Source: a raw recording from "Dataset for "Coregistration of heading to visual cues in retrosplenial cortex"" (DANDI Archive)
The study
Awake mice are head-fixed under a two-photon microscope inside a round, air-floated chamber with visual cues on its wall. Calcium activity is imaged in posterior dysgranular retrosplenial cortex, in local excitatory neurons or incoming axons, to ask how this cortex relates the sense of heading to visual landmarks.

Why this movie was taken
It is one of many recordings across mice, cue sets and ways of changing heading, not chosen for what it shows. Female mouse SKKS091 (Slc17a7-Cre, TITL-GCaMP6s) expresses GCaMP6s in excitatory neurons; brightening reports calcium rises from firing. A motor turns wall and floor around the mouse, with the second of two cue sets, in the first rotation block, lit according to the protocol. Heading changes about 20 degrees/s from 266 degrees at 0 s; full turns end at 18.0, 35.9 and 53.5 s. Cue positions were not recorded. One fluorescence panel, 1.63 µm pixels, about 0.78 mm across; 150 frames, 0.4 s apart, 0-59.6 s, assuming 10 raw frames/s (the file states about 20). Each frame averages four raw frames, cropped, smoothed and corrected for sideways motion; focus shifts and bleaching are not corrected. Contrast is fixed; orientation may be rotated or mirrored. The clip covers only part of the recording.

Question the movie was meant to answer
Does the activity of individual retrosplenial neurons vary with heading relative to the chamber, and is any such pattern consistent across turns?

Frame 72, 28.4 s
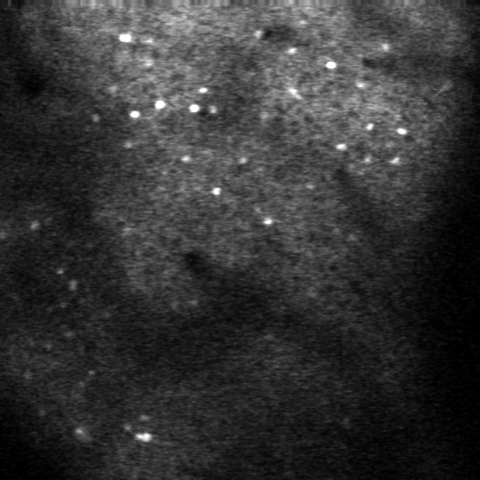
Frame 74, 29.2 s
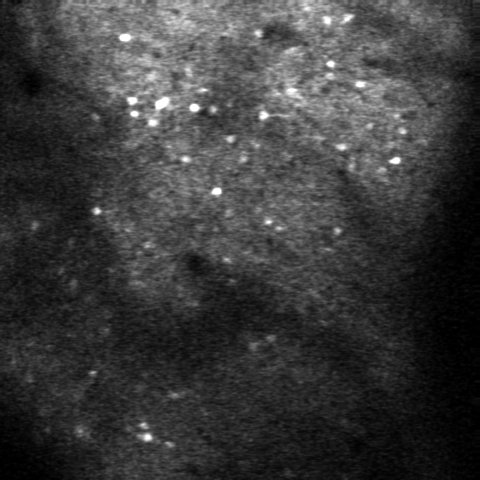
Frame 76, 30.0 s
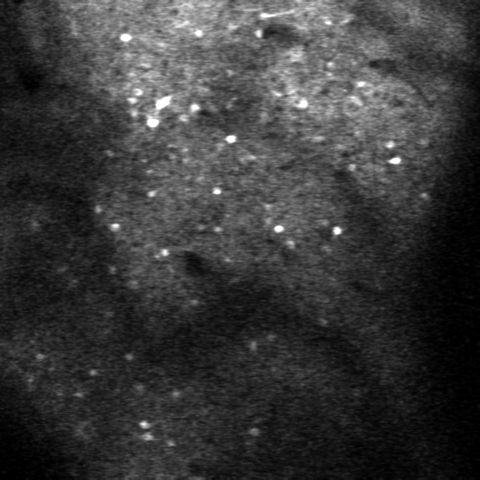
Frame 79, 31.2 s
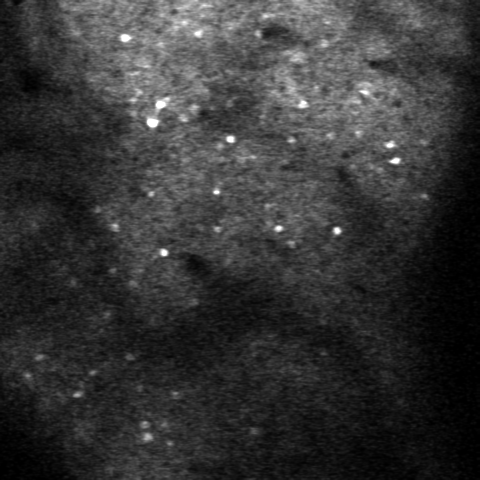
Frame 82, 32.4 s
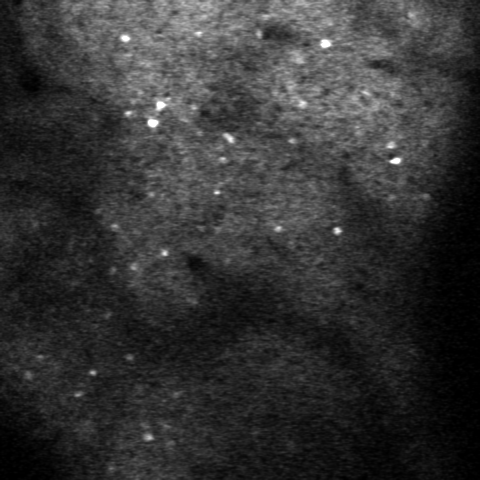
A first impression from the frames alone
Two movement episodes bring up the same neurons in the same two-stage order. Seen: the notes report that the bright set at 59.6 s matches that at 30.0 s. The sheets add that the earlier stages match too. At 28.4 s an upper-left cell, an upper-right cell and three central cells stand out, and spots at the same places stand out at 58.4 s. By 30.0 s and 59.6 s both episodes have moved on to a second set: the upper-left linked pair, the cell just below the central dark patch, one right of the patch with bright processes, a pair lower right of centre, and the second cell above the bottom neuron. The headings differ by about 110-120 degrees, so heading does not set the order. The replay is incomplete: the cell saturated at the left edge of the dark patch at 28.4 s is not bright at 58.4 s. Inference: the brain may follow the same depth path each time the mouse moves, or a movement or arousal event may recruit neurons in a fixed order, or both. The missing cell suggests firing differs even if the path is shared.

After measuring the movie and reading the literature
Brief focus jolt, then shared retrosplenial neuron burst
Twice in one minute of one recording the image of a mouse's retrosplenial cortex briefly changed as if it had slipped to a similar other depth, and an overlapping set of bright spots then lit up; the first time the later part outlasted the slip like a real calcium burst, but a fixed firing order is not shown.

First, what could not be tested: there was no z-stack, structural channel or behaviour record, the second burst is cut off by the end of the clip, and only two episodes exist. Cause is therefore inferred.

The first reader saw two bursts, 30 s apart, with similar neurons in the same two-stage order. The overlap is real. In the second burst 17 of 33 first-stage and 18 of 47 second-stage spots respond again; in 89 other windows neither group exceeds 6. The early-to-late change correlates 0.27 between bursts, above 0.12 elsewhere. Heading differs by about 110 degrees, and other passes at the same headings show nothing similar.

The order is not well replayed. Nine of the seventeen first-stage responders come late the second time, there is no significant order within either stage, and onset ranks do not beat unrelated windows. The cell reported missing appears about a second late.

The first stage coincides with a change in the tissue picture itself. Dark holes in the neuropil, measured with active spots masked, stop matching the rest of the movie at 28.4-28.8 s and 58.0-58.4 s, more weakly the second time. Frames 146-148 resemble the first excursion (0.55-0.58) more than any of 120 frames outside the bursts (maximum 0.46), and simulated motion blur does not reproduce this (0.47). Sideways shifts stay under half a pixel. Spots peaking at this stage of the first burst fade faster than ordinary transients (0.37 against 0.60). A brief slip to a similar other depth is the simplest reading, though depth was not measured.

In the first burst the second stage outlasts the slip. The tissue picture is near normal from frame 75, yet 42 of 47 second-stage spots stay raised over frames 76-80, 26 late-peaking spots decay like controls and upper neuropil is brighter by about a fifth. That is best read as real calcium. In the second burst the last frames are still off-plane (0.595 and 0.621 against 0.665), so the same separation is not shown there.

No other movie repeats it: 0 of 5 opened, 3 of them testable, including eleven excursions in one recording of the same mouse, some of which may be blur.

The source paper corrects sideways motion only and, in the parts read, does not report this. Stable locomotion modulation of single retrosplenial neurons (PMC7438634) and axial motion artefacts (PMC7318612) are already published. What remains is one example of the two combining to imitate a replay, useful as a caution.

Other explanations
Pure focus artefact: fits stage 1 and cannot be excluded for episode 2, whose late frames are off-plane. Against it in episode 1: near-normal texture while 42/47 stage-2 spots stay bright, and normal decay. About 17%. 
Pure fixed neuronal sequence: the coarse order vector beats its null, but 9/17 stage-1 responders arrive late, there is no within-stage order, and no repeat in 3 testable movies. About 6%. 
In-frame blur rather than depth: lowers texture but does not make baseline frames resemble the excursion enough (0.47 against 0.55-0.58). About 3%. 
Heading tuning: headings differ by about 110 degrees and passes at the same heading do not match. About 2%. 
Chance overlap: 17/33 and 18/47 against a null maximum of 6 in each. About 1%. 
Saturation or lateral drift: saturated pixels about 0.1% or less, shifts within 0.4 px. About 1%.

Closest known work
Nearest: PMC7438634 (opened in part): retrosplenial CaMKII neurons are modulated by locomotion, stably per cell over 1-2 weeks (R = 0.41). Same: the same retrosplenial cells can be re-recruited by movement. Differs: locomotion measured there, only inferred here; no onset order. 
PMC7318612 (opened in part): axial shifts of several microns during behaviour create false signals in V1 boutons; it says somata change relatively little. Same: depth change with behaviour. Differs: depth measured there from vessels. 
PMC5557927 (opened in part): reproducible retrosplenial sequences during running, tied to location. Differs: place sequences across a lap, not a brief burst. 
PMC10238096 (search abstract only): arousal-linked neuromodulatory axons across dorsal cortex; a possible drive. 
Left as new: only the single-movie example that a shared texture excursion and a later calcium burst together imitate a two-stage replay.

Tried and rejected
Full-frame and bright-only correlations could not separate depth from activity; replaced by masked dark-hole texture. First stage-1 decay estimate was biased by selecting spots that fell; regrouped by peak frame. The count of stage-1 spots still raised at frames 76-80 (4/33) has the same selection bias and is not used. Onset rho 0.86 fell to 0.44 after de-duplication and a changed criterion, against null windows up to 0.92: not relied on. rec_16005676 excursions last about one frame and may be blur, so it is an imperfect control. 
Processing: rigid registration cannot remove depth shifts; averaging four raw frames can blur a jolt and hides timing below 0.4 s; blur was simulated and did not reproduce the texture match. The sixty-second excerpt cuts episode 2 and limits the sample to two episodes. Frame time assumes 10 Hz (the file states about 20), which would halve all durations; the decay comparison is within the movie and unaffected.

